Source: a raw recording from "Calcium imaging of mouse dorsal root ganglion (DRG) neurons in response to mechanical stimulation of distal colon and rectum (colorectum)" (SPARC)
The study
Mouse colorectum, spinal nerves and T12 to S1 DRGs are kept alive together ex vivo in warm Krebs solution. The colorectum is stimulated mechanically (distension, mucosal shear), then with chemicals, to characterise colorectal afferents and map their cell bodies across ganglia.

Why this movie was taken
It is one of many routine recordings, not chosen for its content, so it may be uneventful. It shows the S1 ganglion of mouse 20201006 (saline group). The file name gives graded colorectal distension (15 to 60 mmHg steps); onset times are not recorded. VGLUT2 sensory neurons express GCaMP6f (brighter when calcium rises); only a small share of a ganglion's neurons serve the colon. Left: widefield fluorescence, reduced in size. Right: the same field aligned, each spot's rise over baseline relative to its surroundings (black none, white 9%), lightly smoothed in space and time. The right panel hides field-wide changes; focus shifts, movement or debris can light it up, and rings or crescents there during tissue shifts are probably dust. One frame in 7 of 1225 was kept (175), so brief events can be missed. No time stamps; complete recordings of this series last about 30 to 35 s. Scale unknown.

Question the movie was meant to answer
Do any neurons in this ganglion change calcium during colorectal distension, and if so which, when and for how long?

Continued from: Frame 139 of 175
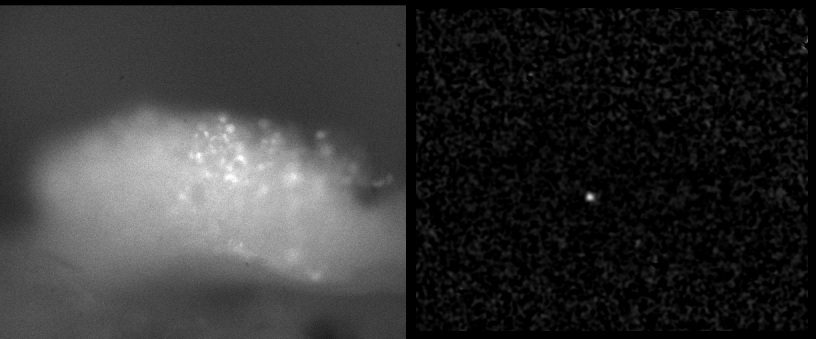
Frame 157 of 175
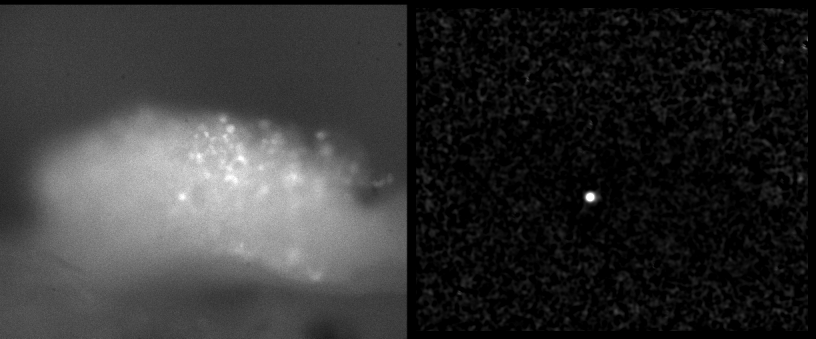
The neuron in the haze between the marginal cluster and the opposite edge keeps its calcium high for the whole of these roughly 3.3 s, making this a sustained response rather than a brief burst. Its signal reaches the 9% ceiling within about the first second. In the fluorescence image its soma goes on brightening more slowly to almost 20% above its earlier level, relative to its surroundings, so calcium keeps building past the ceiling. GCaMP6f in these neurons clears fast enough to resolve single spikes at up to about 4 per second (PMC6513768), so with no decline about 4 s after it stood out, continued spiking is likely, although a large calcium load clears more slowly.

No other soma clearly joins in: a faint patch beside the responder lasts only about half a second and may be scattered light or a neighbour. Dust stays faint and the ganglion lies relaxed, so movement does not explain the response. The colorectum is probably no longer distended, so this is not the behaviour expected of a slowly adapting stretch afferent, which should quieten on release. After-discharge, a response to release, spontaneous firing, input from another tissue, or calcium building up in a failing cell all remain possible.

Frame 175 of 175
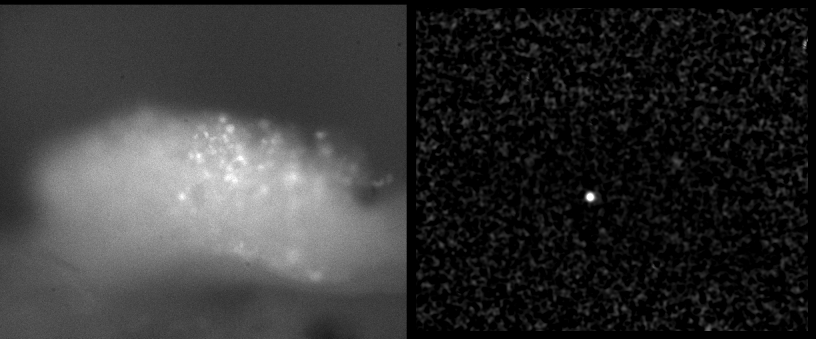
The neuron in the haze between the marginal cluster and the opposite edge remains active to the end, but its calcium has passed its peak. Over these roughly 3.3 s its soma falls from almost 20% to about 16% above its earlier level in the fluorescence image, and its saturated core shrinks slightly, yet the signal stays near the 9% ceiling. Slower firing would let calcium clearance outpace entry. Firing could instead have stopped, leaving a large load to clear slowly.

In about the last 0.8 s the neuron in the middle of the marginal cluster brightens again, to nearly 2%, probably another of its intermittent bursts. The small speck that persists over the bath is dust.

This recording therefore shows one strong responder, active for 7 to 8 s and still raised when recording stops, plus two or three weaker neurons that fire intermittently. The ganglion was pulled four times, each harder than the last, probably by the four distension steps, and no soma rose and fell with those pulls. The strong responder began only after the last release, so a slowly adapting, stretch-sensitive afferent is an unlikely description of it, and silent neurons may simply serve other tissues.

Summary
Sensory neurons in this S1 ganglion carry signals from peripheral endings toward the spinal cord. Spikes that invade the soma open calcium channels, and GCaMP6f brightens. The ganglion is pulled aside and held four times, each time farther, at frames 8 to 31, 40 to 64, 73 to 97 and 106 to 130. Two other recordings of this ganglion move in the same frames, and L6 ganglia of other mice also move in four growing steps during distension. These are therefore probably the 15, 30, 45 and 60 mmHg steps. Steps of 5 s, as used in related work (PMC6513768), would make a frame about 0.2 s and the recording about 35 s.

No soma visibly rises and falls with the four pulls. A mid-cluster neuron holds a weak plateau of about 2 to 3% from about 7 to 12 s, starting before the second pull and ending before its release, then flickers until about 18 s and brightens again in the last second. A blurred, probably deeper neuron beyond the cluster's dense end gives several brief transients, the largest about 3% at 16 s, during pulls and pauses alike. A spot on the opposite edge does much the same, reaching about 2%.

At about 27 s (frame 135), some 0.8 s after the last release, one soma in the haze between the marginal cluster and opposite edge brightens. Its fluorescence climbs to almost 20% above its surroundings-corrected baseline, then eases to about 16%, and is still high when recording ends. The brightest marginal somata never join in.

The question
Partly answered. Neurons do change calcium, but none visibly follows distension. The one strong response lasts at least 7 to 8 s, from frame 135 to the end at 175, and comes after the strongest step has probably been released; only a faint patch on that soma, at frames 127 to 132, overlaps the stretch. The mid-cluster neuron (mainly frames 37 to 78), the deep neuron (mainly 31 to 105) and the opposite-edge spot (mainly 116 to 134) fire weakly with no fixed relation to the steps. A few somata at the cluster's sparse end and on the opposite edge start about 2% high and fade slowly, which could be focus drift, bleaching or calcium recovery. Step times are inferred from tissue movement, not from a pressure record. Brief, deep or field-wide responses could be missed.

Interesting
1. The ganglion's own movement probably records the stimulus, because the colorectum tugs it through the nerve. Confidence is high that the movement is stimulus-locked, moderate for the exact pressures. Logging pressure with each frame would settle this, and would let other recordings without onset times be reread.

2. The strong responder begins after release, not during stretch. It could be a delayed or release response, spontaneous firing, input from another tissue, or calcium overload in a failing cell. Its place stays dark in another recording of this ganglion, but at a different focus. Gut contraction is a weaker explanation if the bath held nifedipine, as in related work (PMC6513768). Confidence in the timing is high, in the cause low. Repeating the steps at this focus, filming until recovery, and a retrograde tracer from the colorectum would help.

3. The mid-cluster neuron is probably spontaneously active: at another focal depth, what appears to be the same soma bursts about ten times with no relation to the steps. Confidence is moderate. Unstimulated recordings, and cutting the nerve between gut and ganglion, would show whether this firing arises in the gut, elsewhere, or in the ganglion itself.

